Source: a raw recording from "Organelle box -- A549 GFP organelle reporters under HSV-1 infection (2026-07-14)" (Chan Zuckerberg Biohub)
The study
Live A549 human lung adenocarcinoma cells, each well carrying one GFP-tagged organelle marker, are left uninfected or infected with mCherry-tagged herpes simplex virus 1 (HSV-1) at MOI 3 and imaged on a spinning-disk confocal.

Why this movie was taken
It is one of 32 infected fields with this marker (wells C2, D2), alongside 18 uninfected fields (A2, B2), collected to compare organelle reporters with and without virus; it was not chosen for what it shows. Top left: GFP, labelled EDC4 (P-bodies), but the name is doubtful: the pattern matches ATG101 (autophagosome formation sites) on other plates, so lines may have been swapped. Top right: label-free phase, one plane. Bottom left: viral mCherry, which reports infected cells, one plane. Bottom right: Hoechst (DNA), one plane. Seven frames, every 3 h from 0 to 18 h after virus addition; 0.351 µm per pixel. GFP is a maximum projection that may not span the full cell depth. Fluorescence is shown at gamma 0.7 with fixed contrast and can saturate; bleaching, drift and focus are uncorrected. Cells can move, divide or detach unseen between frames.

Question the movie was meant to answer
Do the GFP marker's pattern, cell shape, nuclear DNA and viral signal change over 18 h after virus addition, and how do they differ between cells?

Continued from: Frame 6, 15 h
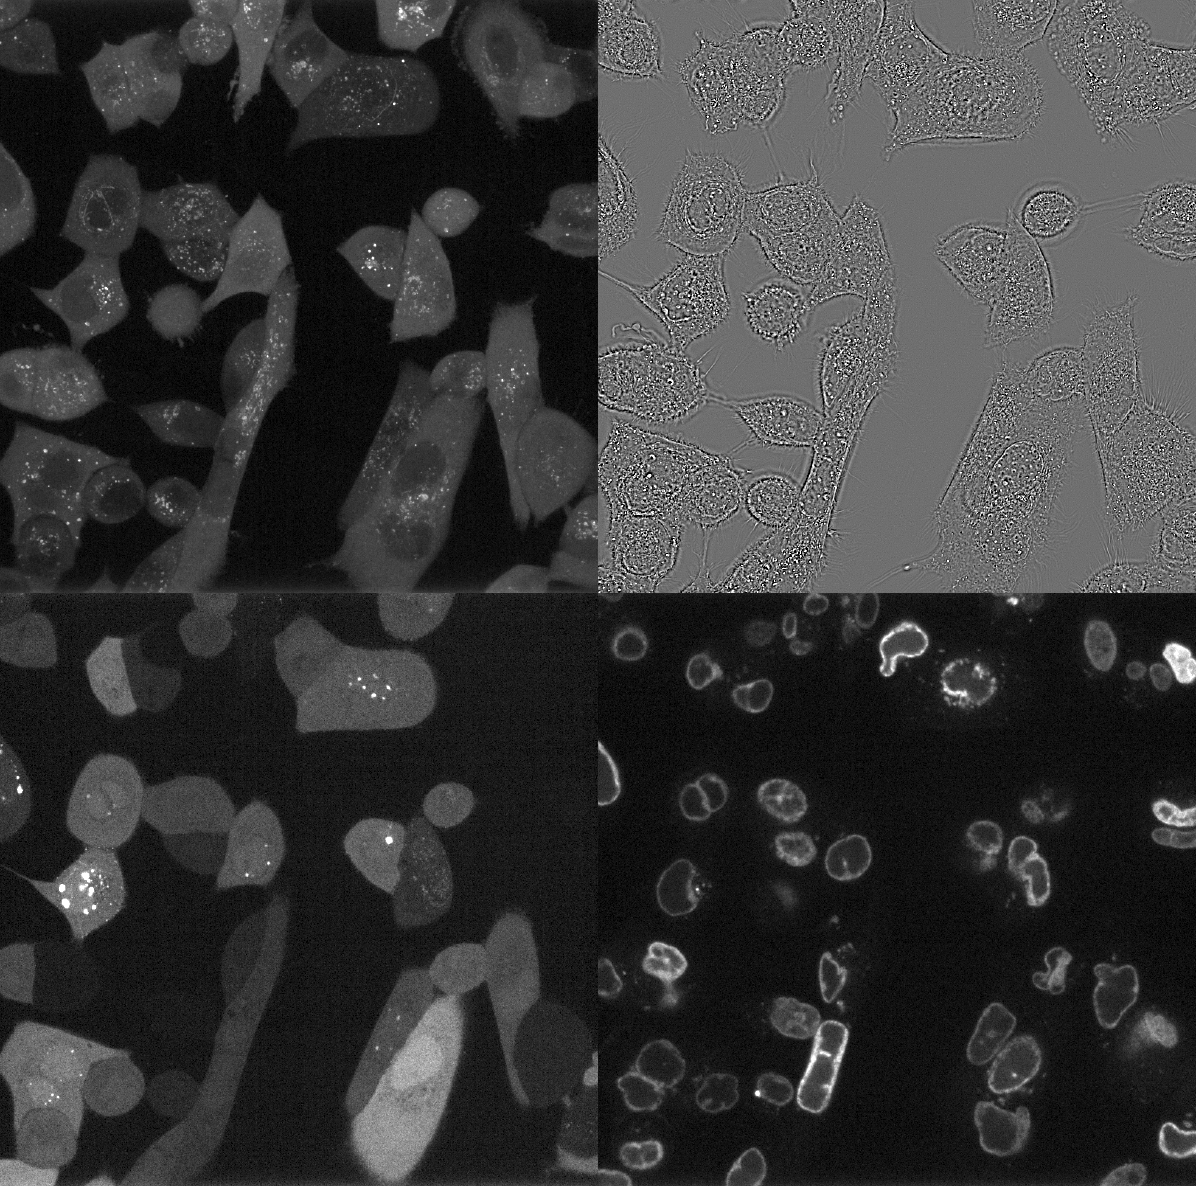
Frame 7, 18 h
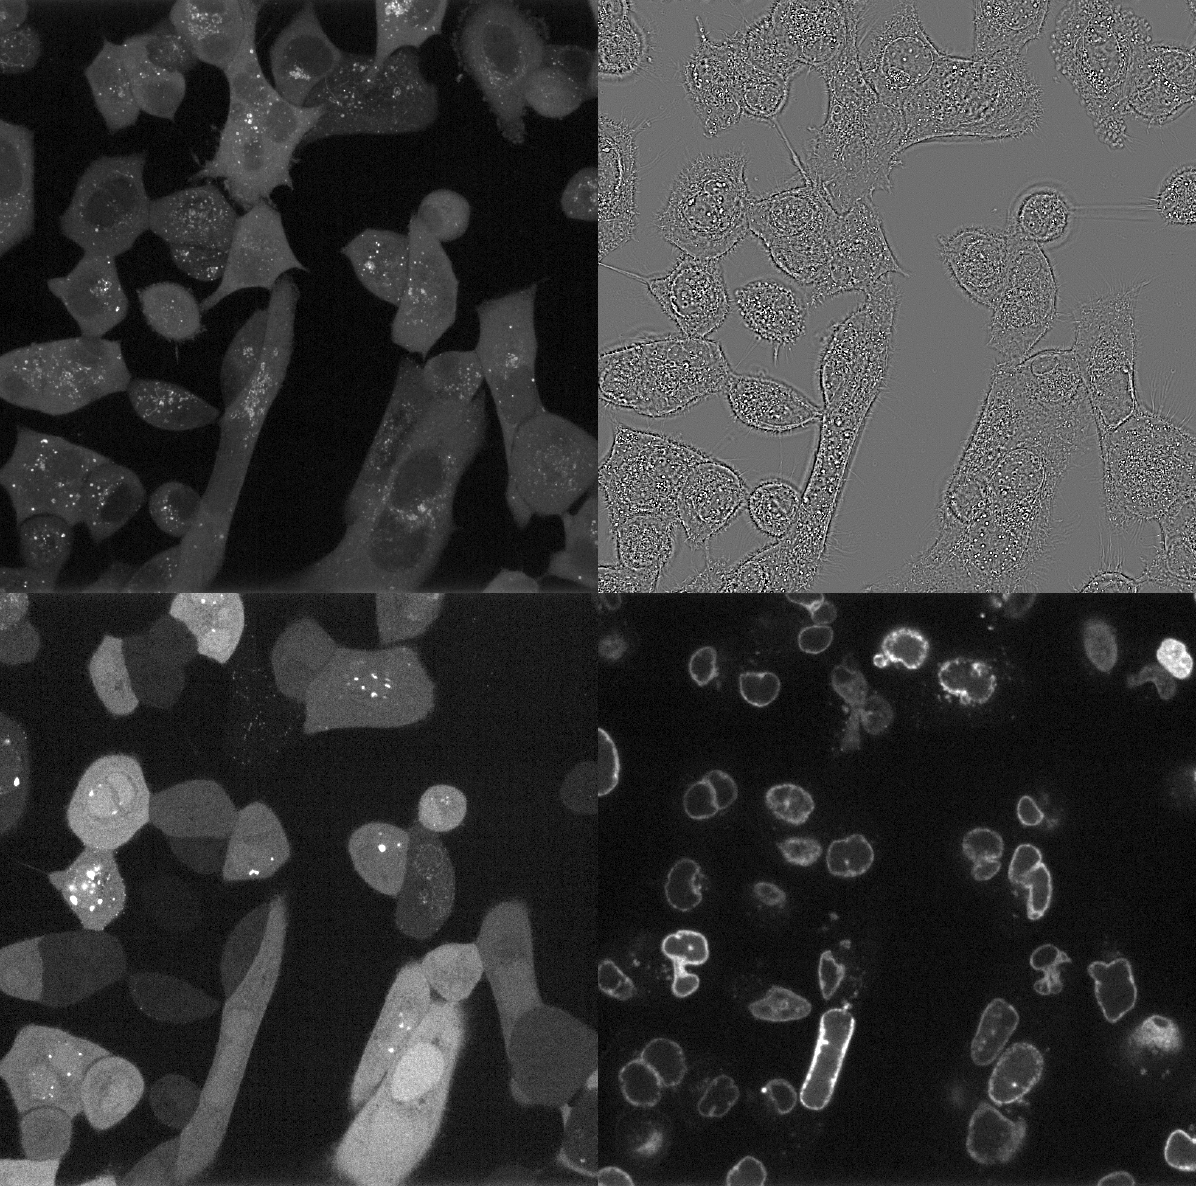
HSV-1 infection deepens mainly in late-starting cells. The spindle cell's mCherry rises about fourfold, and the chromatin strand crossing its nucleus has shrunk to stubs on the rim, leaving one cavity; neighbouring replication compartments have probably merged. The upper central-left cell nearly doubles in brightness and gains nuclear foci, while the first cell changes little, suggesting its reporter accumulation has slowed.

Chromatin displacement before reporter is not a strict rule. The small spindle-shaped cell at left and the broad cell at lower right show more mCherry while their nuclei stay largely textured, although focus limits the latter.

One cell from the upper edge has spread into the gap with only a trace of diffuse mCherry and no clear DNA rim. The tiny mCherry specks over it may be bound or internalised virus or debris. It may be barely starting expression, and even now it can still extend its margins.

The curved GFP lines around the upper central-left nuclei have mostly gone, but the first cell keeps a curved strand and a small GFP ring, and the small spindle-shaped cell has short curved pieces. These structures therefore remodel within hours. Puncta persist across infection stages. Most infected cells remain attached, with no widespread lysis by 18 h.

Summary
HSV-1 turns A549 nuclei into viral factories, and each cell runs the programme on its own clock. At 0 h the cells were mostly spread, with textured chromatin. By 3 h one cell beside the upper gap had a ring of DNA and a trace of mCherry, and at 6 h it was the first clearly positive cell, with bright foci over a nucleus whose DNA was clumped at the rim. Scattered cells followed at 9 h, and most were positive by 15-18 h. The late ones could be slow first-round infections or secondary spread.

As cells progressed, their DNA usually retreated to a thin rim, probably because replication compartments filled the interior. In the long spindle cell, a nucleus still textured at 9 h was rimmed and crossed by strands at 12-15 h, then held one open cavity at 18 h. Cells also narrowed, separated and sometimes rounded, but most stayed attached. GFP puncta persisted throughout, and some infected cells formed curved GFP strands from 12 h.

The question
Yes for viral signal, nuclear DNA and cell shape. Viral signal and DNA change at different times in different cells: compare 0, 6, 9 and 15-18 h. Among measurable nuclei, the share with a DNA-poor centre rose from none at 0 h to more than half at 15-18 h, against 5% or less in three uninfected fields. Cell cover fell from 85% to 54% of this field, and fell in two other infected fields, while it rose in all three uninfected ones. Retraction therefore goes with virus exposure, although by 6 h it already included many mCherry-negative cells.

The GFP marker is a partial answer. Punctum density does not separate the conditions: about 25 per 1000 µm² of cell at 18 h here, 29-35 in uninfected fields, with a fall from 0 h in both. Two changes do go with infection. Nuclei stand out less in GFP (ratio to surroundings 0.55 to 0.87, near 0.5 throughout in uninfected fields), which thicker cells alone could cause in a projection. And a subset of infected cells shows curved or looped GFP strands, not evident by eye in the uninfected fields. The doubtful marker identity prevents a conclusion about P-bodies or autophagy.

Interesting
1. Chromatin displacement often precedes strong mCherry (upper-left pair, 9 h; spindle cell, 12-15 h), yet the small spindle-shaped cell at left is positive with textured DNA at 18 h. Viral genome replication and reporter accumulation may be loosely coupled. I am fairly sure of the order in several cells. Test: frequent imaging with ICP8 or EdC-labelled viral DNA, with and without a polymerase inhibitor.

2. Two binucleate cells behave differently. In the large lower cell mCherry over one nucleus is about 30% above the cytoplasm at 15-18 h and over the other only about 7%, although both are rimmed. In the upper central-left cell, which seems to have divided between 3 and 6 h and rejoined by 9 h, both nuclei become rimmed together. Nuclei sharing cytoplasm may progress separately or in step. Confidence is moderate to low, since overlapping cells or the single plane could mislead. Test: z-stacks with a membrane dye and ICP4 staining.

3. Curved GFP strands appear beside nuclei of the first cell and others at 12 h, and around the upper central-left nuclei at 15 h, and remodel by 18 h. If the marker is ATG101, they could reflect autophagy membranes; HSV-1 induces nuclear-envelope-derived autophagy in several cell types (PMC9655901), though ATG101 has not been shown here to mark it. I am fairly confident that the strands are real and go with infection, but not of their identity. Test: verify the tag by sequencing, then image with lamin and LC3 every few minutes.

